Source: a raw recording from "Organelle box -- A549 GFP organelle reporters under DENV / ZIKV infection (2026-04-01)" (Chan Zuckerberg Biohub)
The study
Live A549 human lung adenocarcinoma cells, each well carrying one GFP-tagged organelle marker (SEC61B, TOMM20, EEA1 or CLTA), were imaged in 3D every 6 h on a spinning-disk confocal. Wells were uninfected or given Dengue or Zika virus.

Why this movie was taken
It is one of 17 Zika fields with the CLTA marker (wells D5 and D6; this is D5), collected alongside Dengue and uninfected fields for comparison. Nobody chose it for what it shows. Left: GFP-tagged CLTA, a marker for clathrin-coated vesicles, as a maximum projection that may not span the cells' whole depth; gamma 0.7, and the brightest parts can saturate. Right: label-free phase, one plane, reconstructed from brightfield. Scale 0.352 µm per pixel. Four frames, at 0, 6, 12 and 18 h after the first; filming began a few hours after virus was added, exact delay and dose not given. No channel reports which cells are infected. Cells can move, divide or detach unseen between frames. Bleaching, drift and focus are uncorrected, and fields of one well may overlap.

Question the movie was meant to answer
In a well given Zika virus, do the CLTA-GFP distribution and the cells' shape, number or arrangement change over 18 h, and if so how?

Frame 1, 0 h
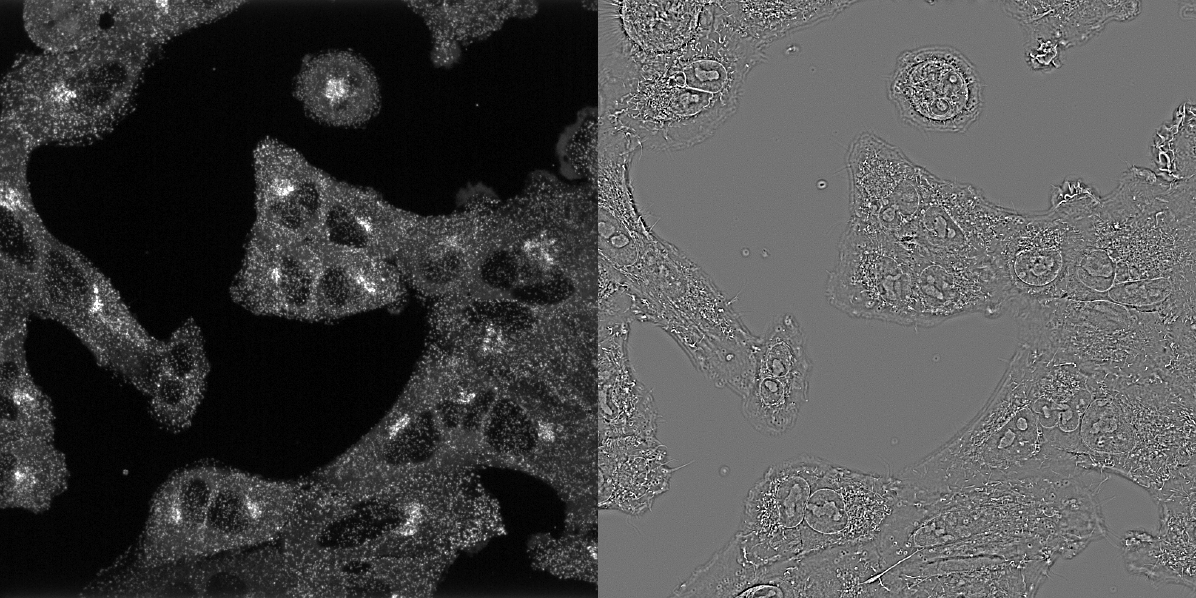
These A549 cells, an epithelial line from a lung tumour, carry GFP on clathrin light chain A, a subunit of the three-legged clathrin complexes that assemble into coats. From other work, these coats bud vesicles from the plasma membrane during endocytosis and from the trans-Golgi network and endosomes for sorting, while unassembled clathrin stays in the cytosol. Zika commonly enters through clathrin-coated pits within minutes (in Vero cells, PMC6500006), replicates on ER membranes and leaves through the Golgi. Because virus was added hours ago, the first entry is probably largely over, so the movie mainly tests whether later infection alters clathrin traffic, adhesion or survival.

At this point the clathrin system looks organised. Most cells hold one bright cluster beside the nucleus, probably trans-Golgi and nearby endosomes, and hundreds of puncta across the cell, likely pits and vesicles, over a dim cytosolic haze. Nuclei exclude the haze; the puncta over them probably lie on membrane above or below.

Most cells are flat, joined in islands with open substrate between them. One isolated cell is compact and round, with at least two nuclear profiles around its central cluster, so it may be poorly spread, multinucleate or recently divided. One rounded cell at the field's corner has no visible nucleus or cluster but a diffuse central clathrin haze, so it is probably in mitosis; clathrin light chain A binds the spindle in other cells (PMC2994903). Folded, mostly puncta-poor sheets at some island edges look like ruffles of living cells. None of this identifies infected cells.

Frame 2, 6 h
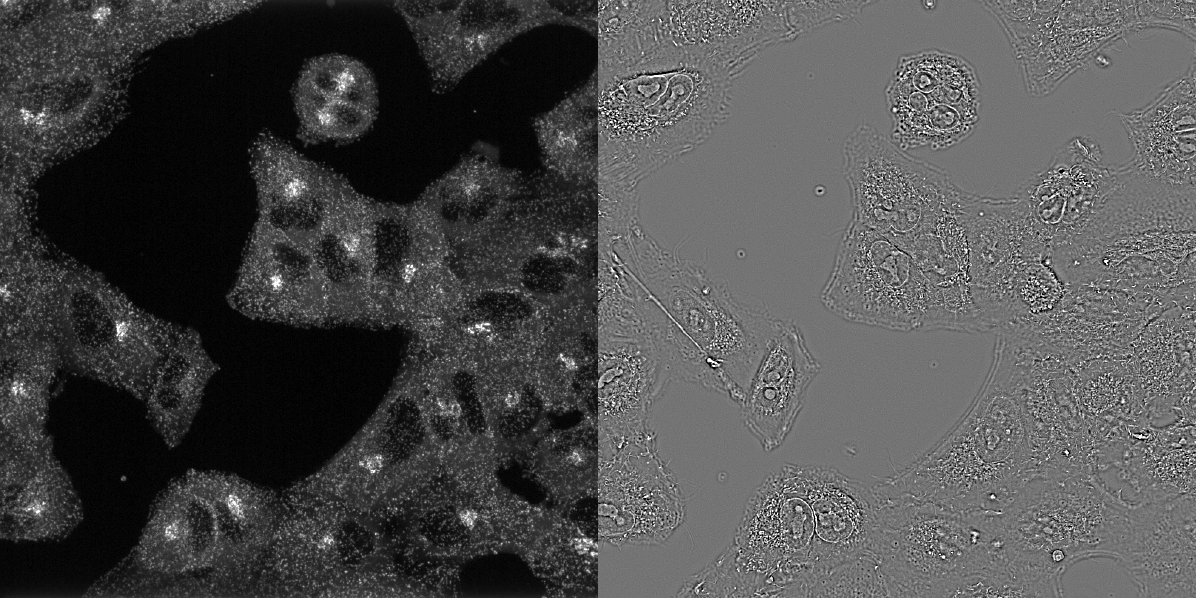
Over these 6 h the cells mainly spread and rearranged, with no sign of clathrin traffic failing. They now cover about 65% of the field, up from 57%. Nuclei within the large island changed places, and the opening within it shrank to small gaps as cell margins moved in. The dense patch of puncta at that opening's edge is gone, probably because the margin there reorganised. Beside two of the earlier ruffled edges there are now spread cells with perinuclear clusters, so those margins were probably advancing.

The isolated round cell remains compact, but its single central clathrin cluster has become two, about 15 µm apart, among about four rounded nuclear profiles. Division without visible separation is possible. Because at least two nuclear profiles were already present at 0 h, splitting of the Golgi-endosome region within one multinucleate or lobed cell is equally possible; no mitosis was caught here. The probable mitotic cell at the field's corner is no longer seen as such, and flat interphase cells occupy that area.

Most cells keep a juxtanuclear cluster and scattered puncta, so Golgi-endosome organisation and coat assembly appear broadly intact. Puncta look slightly finer, but focus could explain that. Nothing here points specifically to Zika.

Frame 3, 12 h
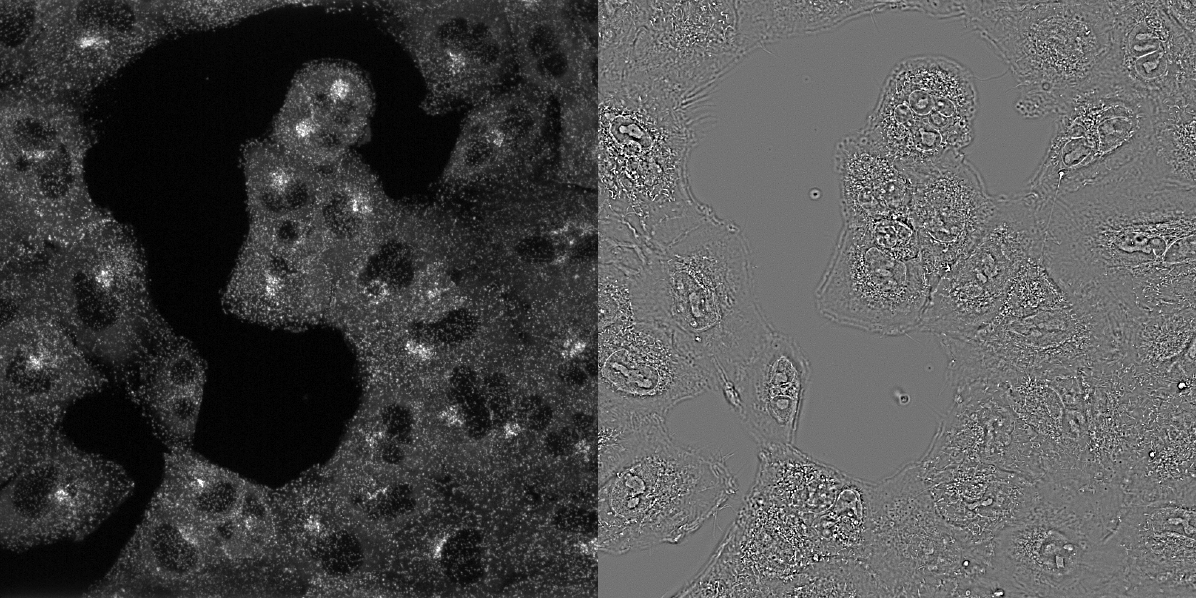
The cells keep spreading and closing the sheet, which now covers about 76% of the field. Island margins moved into open substrate, small gaps on the crowded side filled, and the narrow cell, which shows two nuclei, now touches the pair beyond it. Probably actin-driven protrusion and new cell contacts did this, so adhesion and motility look preserved. That pair, which had two nuclei with a cluster on each outer side, now includes extra small nuclear profiles, through division, nuclear lobing or a neighbour moving in.

The compact body has met the neighbouring island, yet it keeps two clathrin clusters, now about 19 µm apart, and several nuclear profiles with no clear boundary between them. Six hours is long for unfinished cytokinesis, so a multinucleate cell, or two tightly joined cells, is now likelier than daughters still separating.

In that island, a round, clathrin-free profile about 7 µm across now lies between two nuclei, within a larger folded, high-contrast outline in phase. It could be a nuclear lobe, a vacuole or an engulfed body. Zika can cause ER-derived vacuoles in other cells (PMC6971992), but one profile cannot show that here.

Juxtanuclear clusters and puncta persist. The brightest clusters are about 10% dimmer above their surroundings than at 6 h, without measurable broadening; uninfected fields also dim over the whole recording, so this need not be infection. There is no obvious cell loss or collapse of clathrin organisation.

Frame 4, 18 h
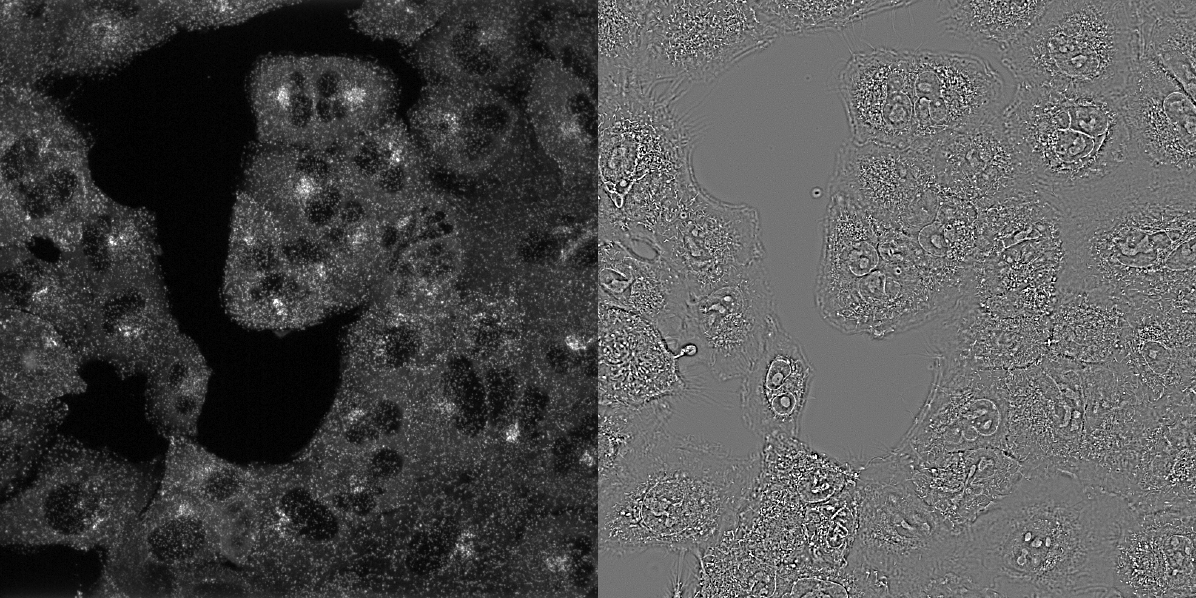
The compact body now reads best as two cells side by side, possibly sisters. It has widened, and its two clathrin clusters, now about 26 µm apart, sit on opposite outer sides of paired, lobed nuclei, with a thin punctate seam between them. The seam is clear only between the nuclei and no boundary reaches the outer margin, so one multinucleate cell is not excluded.

The island below holds about ten nuclear profiles, many of them small, against about five at 12 h, with more clathrin clusters too, through unseen division, cells moving in, or nuclear lobing. It has closed much of the cleft to the neighbouring sheet. The 7 µm profile can no longer be identified with confidence, but a cell at the island's inner side has several small clathrin-free profiles, either nuclear lobes or vacuoles.

In the opposite sheet, one thick cell has lost any visible nucleus or nucleoli and carries a smooth clathrin patch about 5 µm across amid radially arranged organelles. It has probably entered mitosis, with clathrin on the spindle, though its margin is not fully rounded.

Puncta persist, so coat assembly probably continues. Several juxtanuclear clusters, especially in the opposite sheet, are fainter; the brightest ones stand about 17% less above their surroundings than at 12 h, without measurable broadening. Bleaching, flattening or focus could explain this, and uninfected cells show a similar dimming over 18 h.

Cells now cover about 82% of the field, up from 57% at the start, without obvious loss; nothing here can be assigned to Zika without an infection marker.

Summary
Clathrin coats bud vesicles from the plasma membrane and sort cargo at the trans-Golgi network and endosomes. CLTA-GFP shows these as scattered puncta and a juxtanuclear cluster, over unassembled clathrin in the cytosol.

At 0 h most A549 cells are flat, joined in islands, and have a compact cluster. By 6 h the islands have rearranged and an opening has shrunk, and an isolated round cell, which already had at least two nuclear profiles, has gone from one central cluster to two. By 12 h margins have advanced, probably by actin-driven protrusion, and that body has joined the neighbouring island. By 18 h it reads best as two adjacent cells, the gaps are smaller still, and the island below holds more nuclear profiles. Single cells at 0 and 18 h are probably in mitosis. Puncta persist in every frame, so coats probably keep assembling. From 12 h, and more clearly at 18 h, many juxtanuclear clusters are fainter, without measurable broadening.

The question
The movie answers this partly. Cell arrangement clearly changes: cells spread, make new contacts and raise their cover from about 57% to 82% of the field, with no obvious loss. Two uninfected fields fill in as much or nearly so (57 to 89% and 67 to 88%). Cell number probably rises, but unseen division, migration and lobed nuclei prevent a firm count. Clathrin distribution changes little: puncta remain, and the brightest clusters stand about 25% less above their surroundings at 18 h than at 0 h. The two uninfected fields show similar falls, about 17 and 23%, so bleaching, focus or cell flattening are sufficient explanations. No Zika-specific change is visible, but a weak effect in some cells is not excluded, because infected cells are unmarked. In A549 cells at a known dose elsewhere, viral replication surged at 12–16 h and about 30% of cells were infected at 24 h (PMC8265652), so many cells here may be uninfected or early in infection.

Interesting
1. The compact body has one central cluster at 0 h, then two that move apart, about 15, 19 and 26 µm at 6, 12 and 18 h. This suggests sister cells repositioning their Golgi-endosome regions, or one multinucleate cell whose Golgi region split. Low to moderate confidence for sisters, since nuclear profiles were already multiple at 0 h and the seam is clear only between nuclei. Test with DNA and membrane markers every 5–10 min.

2. Cluster dimming is uneven: at 18 h the paired cells keep compact clusters while many sheet cells do not. Uniform bleaching alone would not explain that. It could reflect cell cycle, flattening, local focus or infection state; similar average dimming in uninfected fields argues against Zika as the main cause. In other cells Zika disperses the Golgi at 48 h (PMC8648732), later than this movie probably reaches. Low confidence in an infection effect. Test by staining TGN46, GM130 and Zika envelope protein in full-depth stacks, with uninfected wells.

3. Several island cells hold multiple small clathrin-free profiles at 12 and 18 h. They could be lobed nuclei, micronuclei or vacuoles; in other studies Zika can induce vacuoles (PMC6971992) and cause micronuclei in neural progenitors (PMC5180086). Small grouped nuclear profiles also occur in the uninfected fields, so this is not specific. Low confidence. Test with DNA, lamin and LAMP1 labels plus Zika staining.

